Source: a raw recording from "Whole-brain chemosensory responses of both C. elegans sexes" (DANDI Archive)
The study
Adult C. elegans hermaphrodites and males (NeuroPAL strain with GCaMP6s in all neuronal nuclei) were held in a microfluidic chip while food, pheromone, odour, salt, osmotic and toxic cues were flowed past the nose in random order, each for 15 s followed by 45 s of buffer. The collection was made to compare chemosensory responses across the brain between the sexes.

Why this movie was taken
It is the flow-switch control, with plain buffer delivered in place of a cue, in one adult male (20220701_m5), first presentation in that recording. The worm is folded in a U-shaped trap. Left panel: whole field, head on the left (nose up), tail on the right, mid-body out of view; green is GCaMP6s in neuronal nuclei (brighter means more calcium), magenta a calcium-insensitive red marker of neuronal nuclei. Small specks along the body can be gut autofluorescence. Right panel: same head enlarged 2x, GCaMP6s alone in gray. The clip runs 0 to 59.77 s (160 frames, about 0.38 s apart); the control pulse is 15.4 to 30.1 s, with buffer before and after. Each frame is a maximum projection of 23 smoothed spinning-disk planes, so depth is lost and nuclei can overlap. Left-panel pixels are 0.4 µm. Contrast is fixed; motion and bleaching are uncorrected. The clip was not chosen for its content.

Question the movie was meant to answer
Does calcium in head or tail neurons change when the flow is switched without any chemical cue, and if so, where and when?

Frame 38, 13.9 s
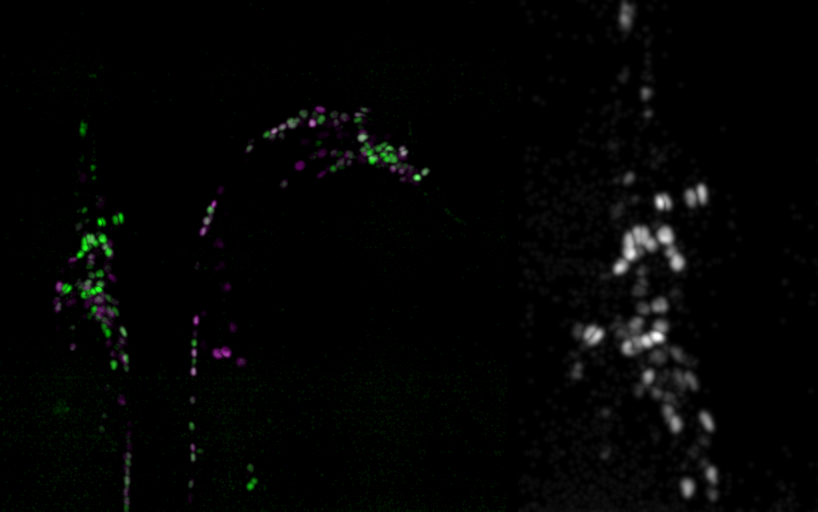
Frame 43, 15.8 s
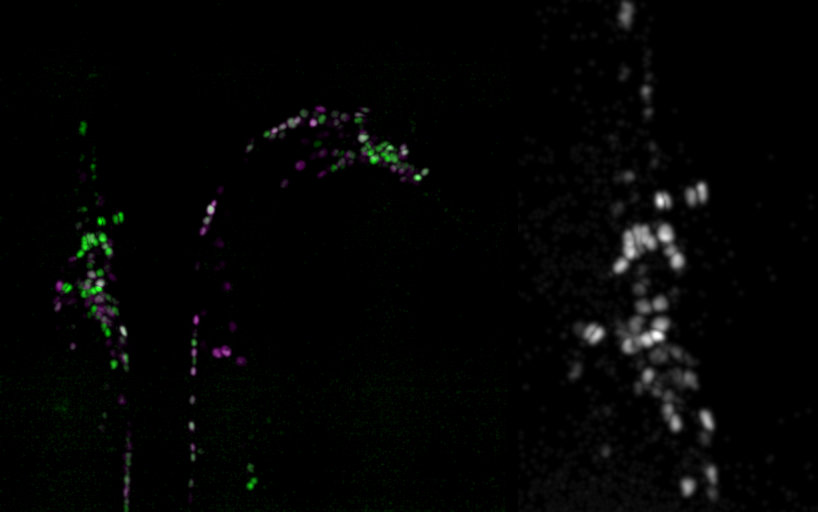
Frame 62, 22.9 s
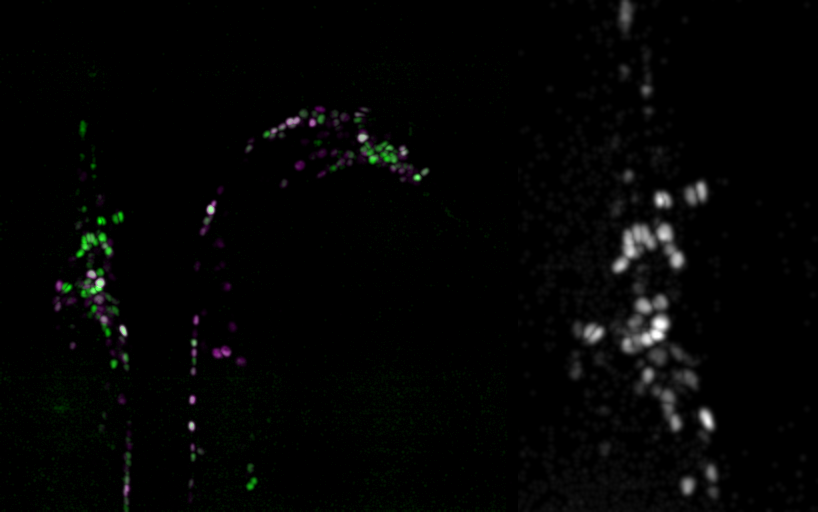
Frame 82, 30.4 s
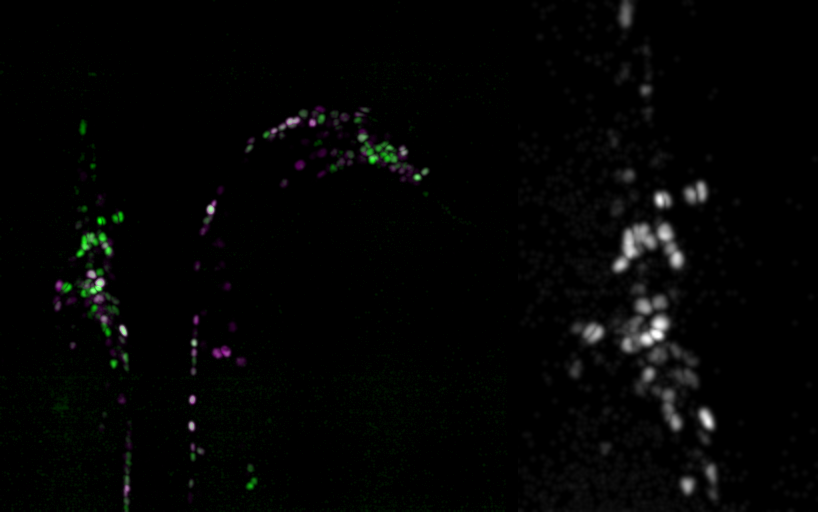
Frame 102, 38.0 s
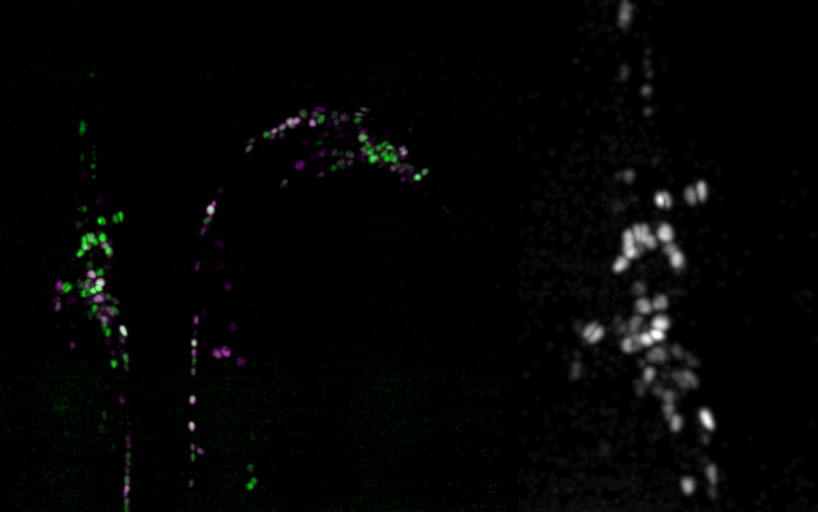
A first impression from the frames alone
One head site falls soon after the flow switch and recovers about 1.2 s after the switch-back, though only buffer was delivered. Seen in my notes from the full clip: it holds through the start of the state change, falls from about 15.5 to 16 s to a little over a quarter of its level, begins to recover at about 31.3 s and levels off by 40 s without overshoot. No other clear change is tied to both edges. Inference: a neuron tonically active in the first stream and suppressed in the second, sensing pressure, shear, temperature or a small difference between the two buffer lines. The fall overlaps the state change, but the recovery happens while that state is unbroken, so the state alone explains the pair of edges poorly. The onset at 15.5 s is early compared with about 1 s fluid delay, which would favour a pressure cue over arriving fluid.

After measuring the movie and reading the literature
One worm neuron quiets during plain-buffer flow switch
In one male worm, during one swap of plain buffer for plain buffer, one nerve cell of 118 measured lost roughly 70% of its signal and recovered after the switch back; whether the switch caused this is untested, because no second buffer swap was available.

What is missing comes first: there was no second buffer pulse, no reservoir swap, no pressure-only test and no cell identity. The observation can be checked, its cause cannot.

In this male, 1 of 118 nuclei shows a substantial dip matching both edges of the buffer-for-buffer switch. After registration and removal of gamma, its gray signal falls from about 0.95 to 0.31-0.38 and returns to 0.93. In magenta, which is much cleaner, it goes from 7.5 to 2.1 and back to 8.5-9. The reader's 'little over a quarter' holds; 'no overshoot' is doubtful, since one trace ends at 1.25 times baseline.

Magenta is described as calcium-insensitive, yet many nuclei change several-fold in it here, in step with green. The labels deserve checking; a simple swap is not proved.

The clip is a maximum projection, so overlap or an axial shift could mimic dimming. Against this, the peak stays in the same place, its summed light falls from 325 to 113 and returns, nearby nuclei change little, and there is almost no motion at the second edge. The raw planes were not seen. Averaging is not an issue: the change is visible frame by frame. Excerpting matters more, because one minute from a long recording cannot show how often such dips occur away from valve edges.

By a noise threshold, the fall begins at 16.2-16.5 s and the recovery at 31.2 s, each about 1 s after its edge. That favours arriving fluid over an immediate pressure cue. A hinge fit, however, puts the fall at the valve edge itself, so the point is not settled. A brain-wide state change starts at about 13 s and may contribute to the fall; the recovery comes while that state persists. A neighbouring site shares only the recovery.

Of five cue movies, two, both hermaphrodites, contain one nucleus matching the time course at the true onset and none at other times. The food male also matches, but so do its nuclei at wrong times, and the other two males do not match. Since all received real cues, these matches may be ordinary OFF responses, and positions differ between worms.

The source paper could not be read. PMC13661047, opened, already reports ON and OFF cells responding more weakly to switches between identical buffers. What remains new is one male example in an unidentified cell. I give a chemical or physical difference between streams about 50%, a mechanical cue 20%, chance 25% and artefact 5%.

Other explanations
1) Sustained pressure, shear or flow-rate difference, mechanically sensed (about 20%). For: hinge onset of -0.1 s and similar dips under two chemically different cues. Against: threshold lag about 1 s. Not separable here.
2) Chance timing of spontaneous or state-linked activity (about 25%). For: single pulse; 118 nuclei searched; the state change starts 2 s before; off-time onsets give 0-2 template hits and 0-5 dip hits. Against: break at both edges, recovery inside an unbroken state.
3) Motion, focus or projection artefact (about 5%). Against: fixed peak, stable neighbours, little motion at the second edge. For: depth is lost, so a small axial shift or overlapping nucleus is not fully excluded.
4) For the two hermaphrodite matches: ordinary cue-evoked OFF responses, not the switch. Likely enough that they are weak support.

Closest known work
Nearest, opened (selected passages): PMC13661047. Head-wide GCaMP imaging with a buffer-to-buffer control of chemically identical flows. It says clustered neurons, including ON and OFF sensory cells, 'responded more weakly but similarly' in buffer-buffer sequences; the Fig 1 suppl 1b caption indicates such cells are plotted. Same: OFF-type response to a switch between identical buffers. Left as new: only one more example, in a male, in another dataset, in an unidentified posterior-head nucleus.
PMC7939084 (opened in part): fluid flow alters sleep over hours; no single-cell switch response.
PMC13690342 (opened in part): whole-network odour imaging; no buffer-switch response in the passages read.
PMC10770330 and PMC3115024 (not opened; search abstracts): cooling and CO2 responses, possible physical or gas cues only.

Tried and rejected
Unregistered dip maps: contaminated by head shift. Exponential fit to gray trace: gave 15.0 and 33.8 s, disagreeing with the frame-level recovery, not used. The gray-panel peak census missed the site, because it is not a separate gray peak. Simple channel swap: not proved, as green and magenta have similar fractional ranges in the other movies. My earlier count of 3 of 5 repeats: cut to 2 after the off-time test. Cell (91,239) starts falling at about 13 s, before the valve. Isoamyl alcohol cell (433,267): rise then fall and sharp rebound, r 0.74. 450 mM NaCl cell (81,203) reaches r 0.947 only with a 2.1 s shift. Amplitude comparison with cue dips dropped: cells not matched, NaCl trace clipped. The ventral-dorsal position fraction varies from 0.55 to 0.81 across worms, which goes against assuming one shared cell.

